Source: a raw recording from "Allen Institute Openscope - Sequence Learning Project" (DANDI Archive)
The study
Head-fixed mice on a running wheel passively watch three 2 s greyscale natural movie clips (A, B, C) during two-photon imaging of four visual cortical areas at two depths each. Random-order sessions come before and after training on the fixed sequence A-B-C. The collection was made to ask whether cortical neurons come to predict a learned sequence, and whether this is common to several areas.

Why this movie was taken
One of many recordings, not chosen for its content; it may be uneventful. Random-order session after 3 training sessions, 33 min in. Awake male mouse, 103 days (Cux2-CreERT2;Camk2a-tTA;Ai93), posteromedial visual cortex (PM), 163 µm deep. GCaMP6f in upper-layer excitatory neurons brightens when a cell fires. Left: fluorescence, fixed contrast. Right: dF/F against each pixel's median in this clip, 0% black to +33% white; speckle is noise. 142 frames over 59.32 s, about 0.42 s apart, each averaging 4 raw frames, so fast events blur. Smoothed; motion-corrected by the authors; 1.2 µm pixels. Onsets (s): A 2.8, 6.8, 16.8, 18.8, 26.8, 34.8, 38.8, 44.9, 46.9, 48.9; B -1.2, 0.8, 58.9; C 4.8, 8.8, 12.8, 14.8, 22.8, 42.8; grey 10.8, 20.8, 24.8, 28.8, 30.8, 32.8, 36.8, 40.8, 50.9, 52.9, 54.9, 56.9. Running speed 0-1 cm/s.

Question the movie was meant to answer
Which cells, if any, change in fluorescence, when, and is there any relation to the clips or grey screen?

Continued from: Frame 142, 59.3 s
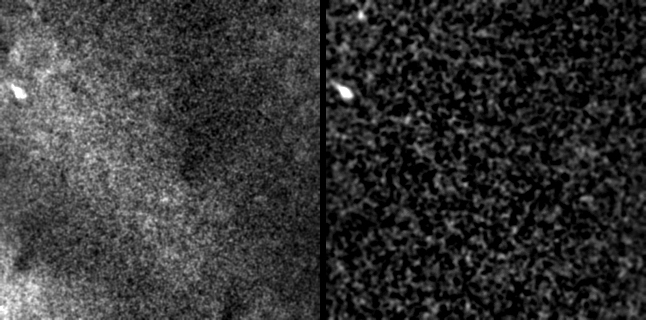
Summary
Layer 2/3 excitatory neurons of PM integrate input from primary visual cortex with local and top-down signals. Their spikes admit calcium, which GCaMP6f reports as a flash that fades within about a second. Over this minute firing was sparse: small sets of somata flashed briefly and most of the field stayed at noise level (0.0, 32.0 s).

The active cells formed groups that returned with each clip. In A, one soma led at about 0.3 to 0.6 s, and three others across the field mostly peaked at 0.5 to 1.0 s (3.4, 17.7, 35.8, 45.4 s). In C, a distant soma fired at 0.2 to 0.8 s (5.5, 9.3, 15.6 s) and another pair near the end (24.4, 44.6 s). Near the end of B, two different sites fired (0.4, 2.5 s). Each group fell silent within or just after its clip, as expected for brief bursts.

Grey was often quiet but not always. Three somata fired mainly in grey (38.3, 42.5, 51.3 s), and many sites lit together at 54.3 s before mostly fading within a second. An edge neuron fired in C, in grey and in B. With the mouse nearly still, running is an unlikely driver.

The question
Yes: the movie shows which cells change and when, and many are tied to the clips. The four main A sites rose in all ten A clips, if weakly at 6.8 and 26.8 s, to about 7–42% above baseline, and did not exceed about 6% in grey or C. The leading C soma rose in all six C clips (9–51%) and not in A, though it barely rose in the last. Of the 25 strongest sites, 14 were locked to A or C more tightly than any time-shifted copy of their own trace. In the same mouse's recording five days later, cells at the matching places mostly again preferred A or C, and the main late-B cell fired near the end of every B. This resembles the time-fixed episodes seen in V1 during natural movies (PMC8397750).

B was barely sampled here, and activity in grey shows that clips are not required. Weak or missing transients do not prove silence, because single spikes often go undetected in such imaging (PMC8060029). The A responses show no consistent dependence on what came before. Random order and one minute cannot show sequence learning or prediction.

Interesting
1. A neuron at the field edge fired in five of six C clips, but also strongly in grey (12.6, 56.0 s) and once in B (59.3 s, not in the B at 0.8 s). It may prefer C and also follow internal state. I am fairly sure of its identity and unsure of the cause. Test: trace it over the whole session against clips, pupil size and eye position.

2. Moments of one clip changed strength separately. Over the six C clips the leading soma went from about 42 to 9%, while one late cell went from about 14 to 30%, with a peak of 52%. This could be independent gain of each response, recent stimulus history (the last two C clips followed grey) or chance. Confidence is low. Test: follow both cells through all C clips, sorted by the preceding stimulus.

3. One soma fired for seconds after A gave way to grey (37.0–38.7, 51.3–53.9 s), more weakly at 21.5 and 25.7 s, and not in clips. It could signal the clip's end, or a missing next clip, or be spontaneous, since it stayed silent after other clips (28.8, 40.8 s). Prediction is a guess. Test: compare all clip-to-grey changes with continuing grey, before and after training.

4. The widest co-activation came in continuing grey (54.3 s), with the largest diffuse rise. I am moderately sure that cells fired, because several stayed bright afterwards, but a brief focus shift probably added to it. Replay is unlikely, since few of its sites belong to the clip groups. Test: check focus at the full frame rate and compare with the other planes.

